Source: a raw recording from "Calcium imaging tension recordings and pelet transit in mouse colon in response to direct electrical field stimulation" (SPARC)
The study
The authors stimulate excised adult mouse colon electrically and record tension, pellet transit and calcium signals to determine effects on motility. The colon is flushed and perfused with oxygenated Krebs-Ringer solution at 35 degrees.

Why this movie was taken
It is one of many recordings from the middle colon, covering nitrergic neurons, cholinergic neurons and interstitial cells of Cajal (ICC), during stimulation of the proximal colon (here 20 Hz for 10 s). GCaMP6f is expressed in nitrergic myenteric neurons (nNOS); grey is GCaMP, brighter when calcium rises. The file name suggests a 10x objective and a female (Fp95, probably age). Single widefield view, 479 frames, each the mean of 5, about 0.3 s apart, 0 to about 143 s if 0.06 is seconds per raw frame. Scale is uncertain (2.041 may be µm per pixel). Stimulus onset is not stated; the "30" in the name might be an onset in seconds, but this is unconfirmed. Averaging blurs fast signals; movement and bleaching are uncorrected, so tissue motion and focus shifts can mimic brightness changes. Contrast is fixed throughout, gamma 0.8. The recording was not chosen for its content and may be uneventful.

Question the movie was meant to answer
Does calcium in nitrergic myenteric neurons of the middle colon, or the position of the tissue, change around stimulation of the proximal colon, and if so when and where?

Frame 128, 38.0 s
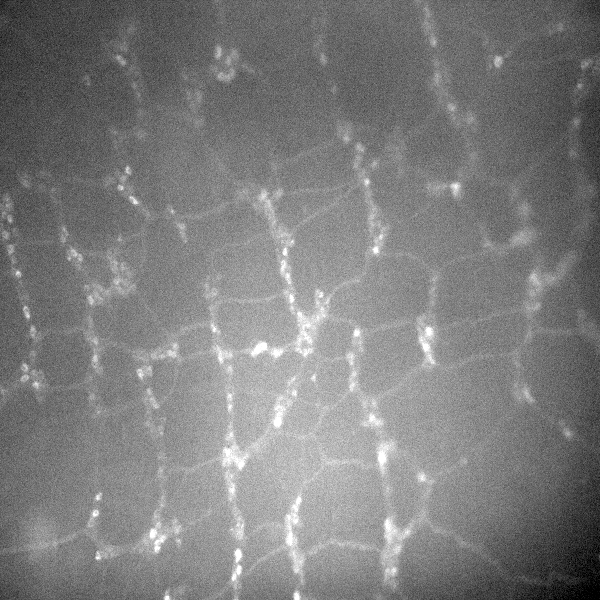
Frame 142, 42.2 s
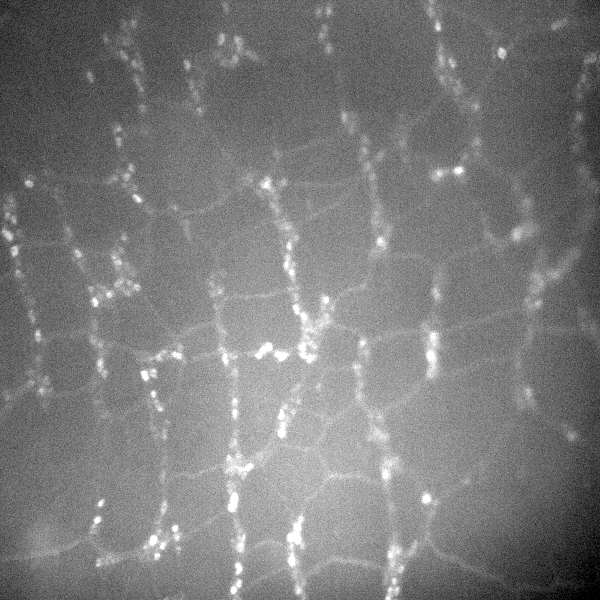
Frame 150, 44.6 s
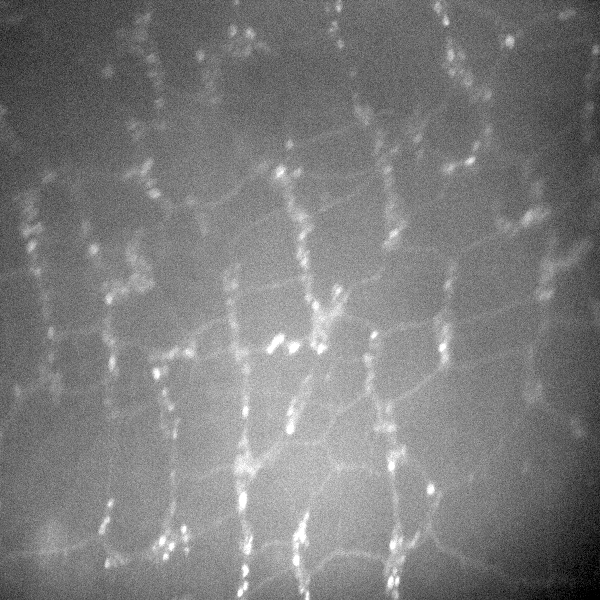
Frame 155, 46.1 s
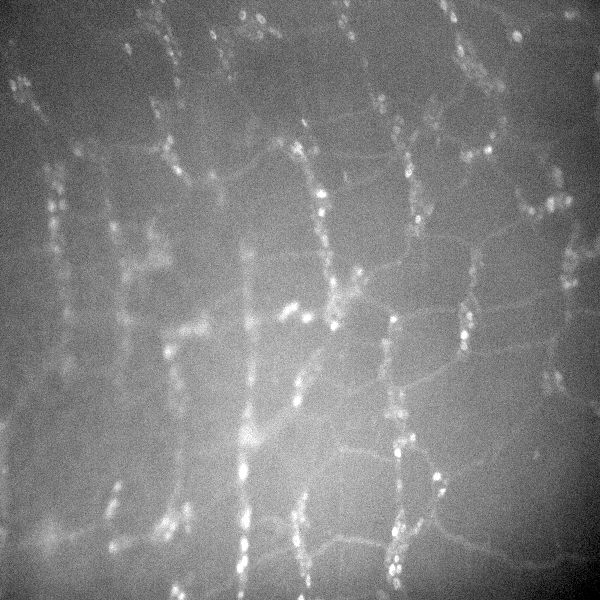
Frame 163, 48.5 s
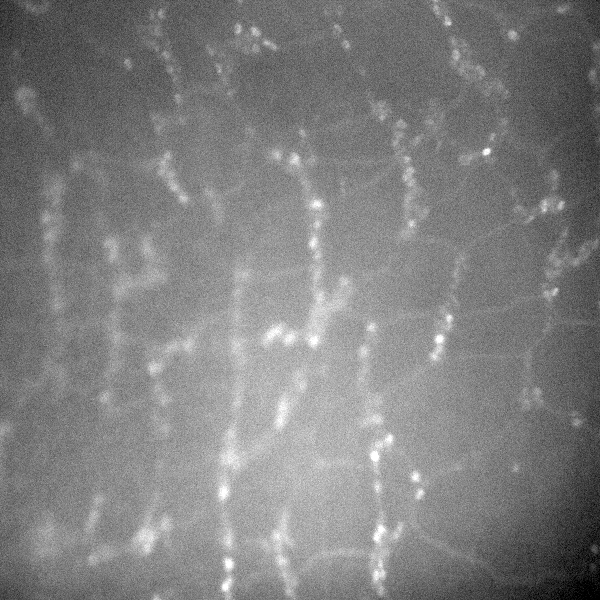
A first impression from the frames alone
Nitrergic fibre mesh between the ganglia appears at or before the strong cell-body response and fades sooner. Seen: at 36.5 s (frame 123) mesh strands near the lower central chain are faintly visible while most cell bodies are still near rest. By 38.0 s the whole mesh is bright, with three-way junctions and long cross-links. By 42.2 s strands are fainter while many cell bodies stay bright. Established: thin processes load and clear calcium faster than cell bodies, and nitrergic neurons include descending interneurons. Inference: the stimulus may enter this region through nitrergic axons running along the gut and crossing the circumferential ganglia, with cell bodies recruited later by synapses or by antidromic spikes. Geometry alone could also produce the faster strand signal without any real lead.

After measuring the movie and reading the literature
Nerve strands brighten slightly before most cell bodies
In two of three recordings of nitrergic neurons in the mouse colon, thin nerve strands brightened about half a second ahead of most cell bodies at the time of stimulation; slower calcium build-up in the larger cell bodies is the likeliest reason, but this is untested.

First, what is missing: deciding whether axons truly lead needs unaveraged frames and recordings under nicotinic block or tetrodotoxin. None was available, so the cause is untested.

What is seen: the nitrergic mesh between ganglia lights up as the cell bodies do, over frames 123-130, on a background that was flat until frame 122. Strands rise faster than the pooled cell bodies. With 45 strands and 90 bodies the half-rise lead is 1.9 frames (95% interval 1.3-2.5); other masks gave 0.9 to 2.3 frames, one with an interval spanning zero. The lead is present in 2 of 3 nitrergic movies, including one with almost no movement. It is absent in the third, and the two cholinergic movies do not settle it. 'Fades sooner' is not established: the curves meet by frame 142 with one mask, though a looser mask kept strands lower.

Averaging five raw frames blurs onset by one frame, so the difference at onset cannot be resolved. Pooled strands have just left baseline at frame 122 and bodies have not. Averaging would not by itself create a two-frame lead at half-rise, and clipping, halo and the search filter were excluded in two movies. Mask choice clearly changes its size. If the likely source paper's 20 frames/s holds, a frame is 0.25 s, onset falls at 30.5 s against a stated stimulus at 30 s, and the lead is about 0.25-0.6 s.

The likeliest reason is slower build-up of signal in large cell bodies. A leaky copy of the strand signal beats a fixed delay in 81% and 92% of resamples in the two movies with a lead, and in the still movie a fixed delay fails to predict the bodies' early rise. Single-relay delays in this plexus are tens of milliseconds, while thin processes of cultured neurons lead the soma by up to a second. Against this, an earlier mask slightly preferred a delay, the fitted leak varies about twofold, the main movie's first frames fit a delay better, and only 10 of 90 and 3 of 42 bodies keep up with the pooled strands. Slow recruitment of bodies by repeated or multi-step input remains possible, at about one in five to one in four.

PMC11937701, very probably the source, reports that most nitrergic neurons respond before the contraction and treats strands only as anatomy in the passages read. The nearest published pattern is PMC9795003. What is left as new is a small timing difference in this tissue, of modest interest.

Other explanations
1. Axons first, bodies recruited over the next half second by summating or multi-step input: about 25%. For: pooled strands rise by frame 122; only 10 of 90 and 3 of 42 bodies reach half-rise with pooled strands; the source paper describes slow accumulation of activity in some proximal-stimulation cases. Against: a few bodies respond as early as single strands do; one synaptic delay is too short. No drug test available.
2. Pooling: a strand holds many axons, so the earliest axons can set its timing while each body counts alone. Probably contributes; cannot be separated from 1 here.
3. Movement, focus, mask or filter artefact as the whole cause: about 10%. Against: clear in other2, where shift is at most about 2 px, and without max-filter or saturated bodies. For: size varies with mask and the lead is absent in other3.
4. Antidromic spikes in bodies: would also give near-simultaneous onset; untestable here.

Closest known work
PMC11937701 (opened, passages): same preparation and stimulus, and the population response of nitrergic bodies; no strand timing in the parts read.
PMC9795003 (opened): cultured hippocampal neurons, Fura-2, field stimulation; thin processes rise before the soma by up to 1 s. Same pattern; differs in cell type, dye and use of dendrites.
PMC8365335 (opened): cholinergic GCaMP6f mouse colon with connective stimulation; supplies millisecond delays.
PMC4639702 (opened): nNOS-GCaMP3 colon; says fibre activity could not be resolved at low power.
PMC4856478 (varicosities in the motor complex): not in the open collection, unread, and could hold related data.
Left as new: only a measured strand-over-body lead in nitrergic colon during proximal stimulation, in 2 of 3 movies.

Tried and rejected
First registration failed on a library argument and was rewritten. A first segmentation counted strand points as bodies in other movies. A strict one left 5 strands in the main movie. Mask cut-offs were set by eye. The earlier claim that the fastest quarter of bodies match strands was circular; it was cross-validated and holds for that pooled quarter, but few single bodies reach half-rise by the pooled strand time. The earlier 'same frame' onset was softened to within about one frame. Spatial gradients: none. Frames after about 150 not used for fading. Not run: raw frames, drug movies, Kit movies.

